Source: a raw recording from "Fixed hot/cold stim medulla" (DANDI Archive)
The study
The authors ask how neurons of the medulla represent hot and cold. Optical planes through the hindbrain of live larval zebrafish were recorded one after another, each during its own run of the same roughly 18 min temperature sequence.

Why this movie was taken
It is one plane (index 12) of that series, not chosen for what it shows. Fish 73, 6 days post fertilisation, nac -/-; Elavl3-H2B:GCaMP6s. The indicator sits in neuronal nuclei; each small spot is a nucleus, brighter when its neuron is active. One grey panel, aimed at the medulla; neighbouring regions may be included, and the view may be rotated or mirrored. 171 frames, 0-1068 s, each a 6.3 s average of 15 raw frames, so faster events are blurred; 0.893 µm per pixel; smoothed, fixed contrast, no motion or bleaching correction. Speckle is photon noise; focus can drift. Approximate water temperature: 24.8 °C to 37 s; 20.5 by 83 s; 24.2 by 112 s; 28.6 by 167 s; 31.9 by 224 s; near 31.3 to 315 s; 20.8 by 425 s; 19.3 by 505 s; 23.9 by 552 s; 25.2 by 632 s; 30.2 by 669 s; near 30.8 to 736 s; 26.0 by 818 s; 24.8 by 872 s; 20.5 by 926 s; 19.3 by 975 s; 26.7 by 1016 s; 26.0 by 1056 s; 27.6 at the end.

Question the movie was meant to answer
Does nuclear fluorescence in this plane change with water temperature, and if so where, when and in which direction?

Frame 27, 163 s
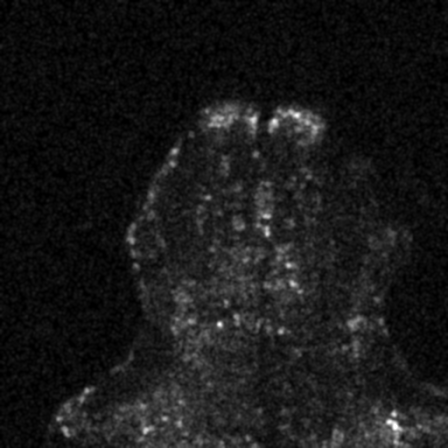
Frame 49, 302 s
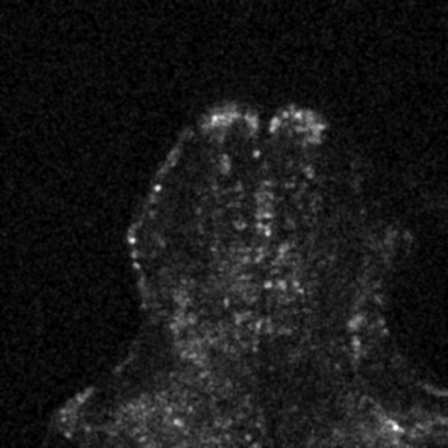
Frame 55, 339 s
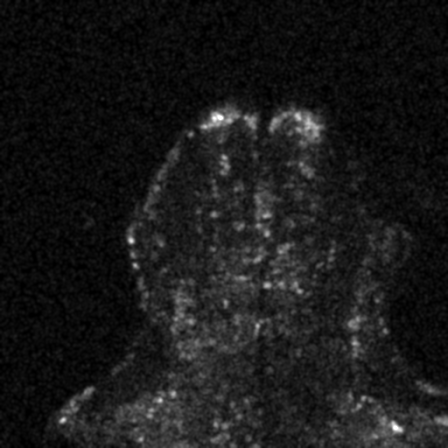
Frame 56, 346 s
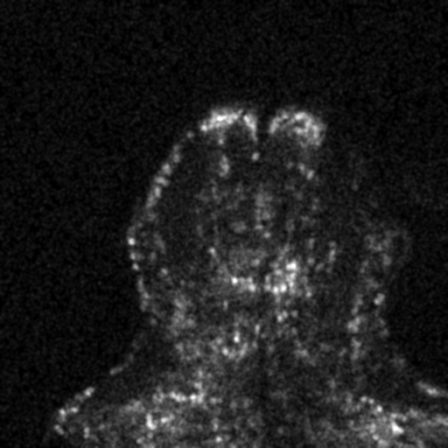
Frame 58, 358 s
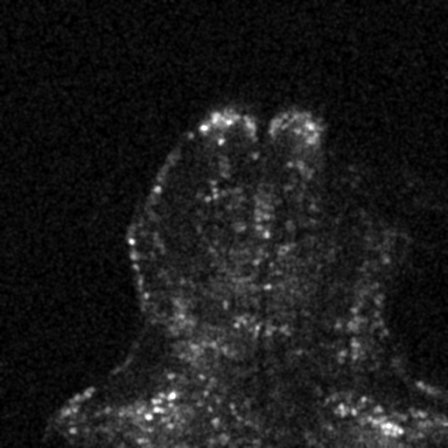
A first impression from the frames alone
Heating neurons gated by already-warm water: an AND-like code for rising temperature and warmth. The frames show the same few nuclei intense at 163-182 s, 214-239 s and 660-666 s, faint on the hot plateaus (270-302 s, 697-729 s), and silent on the rewarmings from cold (101-119 s, 521-547 s, 1005 s), some of which are about as fast. A pure rate detector should fire on every fast warming, and a pure heat detector should hold on the plateau. My inference is a threshold heat input that adapts quickly, or a rate signal gated by absolute warmth. Such cells could warn of approaching noxious heat. The midline column beside them barely changes, which argues against refocusing.

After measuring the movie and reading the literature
Hindbrain pair brightens as water warms above 28 °C
Two neurons on one side of one larval fish's hindbrain lit up briefly on the three warmings that went above 28 °C, and not on the three that stayed below; a fast-tiring heat signal with a set point fits best, but the test that would prove it was not part of this recording.

What decides the mechanism is missing: these cells were never given a fast warming from cold that passed 28 °C, tail movement was not in the data, and no matching pair was found in another fish. What follows is a secure observation with a provisional cause.

Two nuclei beside the hindbrain midline, in one fish, responded on 6 of 6 warmings ending above 28 °C and 0 of 6 ending at or below 27.1 °C, over two runs in neighbouring planes. They are probably the same two cells seen twice. They were quiet on the plateaus on average. Another nucleus in the plane fired on all six warmings, so warming from cold was detectable. Followers lie almost only on one side.

Processing is unlikely to have made this. Drift was small and corrected; the surroundings and midline column stay flat. Fixed contrast and gamma alter amplitude, and brightest pixels can clip, but neither can choose three ramps of six. Averaging over 6.3 s and slow nuclear GCaMP do blur onset, threshold and decay, so the adaptation time is not a neural measurement. The whole run was used, not an excerpt; water temperatures are approximate.

The first reader's idea that the water must already be warm is not supported: two of three effective ramps began near 25 °C. Onset fell at 28.1-28.6 °C in 3 of 4 such cases. A heat signal above about 27 °C that adapts quickly fits best and predicts the late silence. But warmth multiplied by rate is almost as good and ties in plane 13.

Several results go against a clean threshold. In plane 12 one response began at 25.9 °C with a plane-wide burst and was strong at 26.9 °C, where other ramps gave nothing. The pair flashed during cooling at 346 s and weakly at 792 s. The silent fast ramp missed the threshold by only about a degree, and every silent ramp followed cold, so suppression by cold remains open. The opposite set of ramps yields as many selective cells. Candidates in plane 5 and fish 94 fired although their late ramp peaked below 28 °C.

Fish 89 offered a substitute test, a ramp from 17.8 to 30.1 °C. Some cells fired cleanly on it, but as a group they did not exceed chance: 5 of 10 against 69 of 244 nuclei, P = 0.12. I therefore claim nothing beyond the pair.

The nearest paper opened, PMC10310322, already reports hindbrain cells computing rate of heating. What may be new is the silence below about 27 °C, in one pair in one fish.

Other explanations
1. Warming rate multiplied by current warmth (the AND code without a warm-start requirement), about 18%. Nearly the same fit; tied in plane 13; this stimulus cannot separate it from adaptation above a threshold.
2. Gate set by warm starting water or recent warmth, about 5%. Ramps 2 and 5 start near 25 °C; it over-predicts the held-out ramp for A (0.50 predicted; error 0.083), though in plane 13 its error is close to the best (0.022 vs 0.017). Suppression by the preceding cold cannot be ruled out in fish 73, because every silent ramp followed cold.
3. Swim, struggle or arousal cells recruited by heat, about 15%. For: they join bursts at 346 and 792 s, and in plane 12 begin with the 150 s burst. Against: heat onsets are not plane-wide jumps (207-219 s: 22nd-72nd percentile; 653-659 s: 59th-63rd; bursts: 98th-99th), and plane 13 responds without a burst. Image shift steps at 213 and 659 s in plane 12 are at the 91st-93rd percentile, so small movements then are possible.
4. Warming relative to a slow baseline: predicts 0.77 where A stays at baseline; rejected for A, but not separable on B in plane 13 (0.085 vs 0.081).
5. Pure rate or pure heat level: R2 0.19 each for A; rejected.
6. Focus or drift artefact, about 2%: flat rings and midline column, transient timing.

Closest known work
Nearest opened: PMC10310322 (Costabile et al. 2023 eLife). Larval zebrafish, same indicator, random 22-30 °C stimuli; a receptive-field cluster found almost only in hindbrain computes rate of heating over short timescales; absolute-temperature and nonlinear cells are also described. Left as new: one one-sided pair that stays silent on fast warming below about 27 °C. I read passages, not the whole paper.
PMC10624821 (Drosophila, opened): transient thermal ON neurons priming heat escape; independent of direction and absolute temperature, threshold on rate.
PMC12151342 (opened): zebrafish mixed thermosensory-motor neurons, behaviour and modelling; no such imaging in the passages read.
PMC5985529 and PMC4669073 (heat-evoked swimming; heat perception) could not be opened: leads only. PMC10849091 also failed.

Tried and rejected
Same-triple search elsewhere: rec_16127270 (plane 6) 0, rec_16127269 (plane 5) 2, fish 94 0, fish 89 6 cells; planes 5 and 6 and fish 94 are no better than other triples. Selecting without the late ramp adds cells that fire although it peaked below 28 °C: plane 5 (315,264) at 0.78 and fish 94 (280,415) at 0.67, so one threshold does not fit all such cells. Wider correlation list for A: shifted nulls reach 112 and 54 peaks, not trusted. Template counts across movies: uneven nulls, not used. Fish 89 support as a population: not above base rate, withdrawn. Fish 89 (283,365) fires irregularly near 25 °C and is another type. Mirror positions (244,266) and (241,284) are cold-driven.

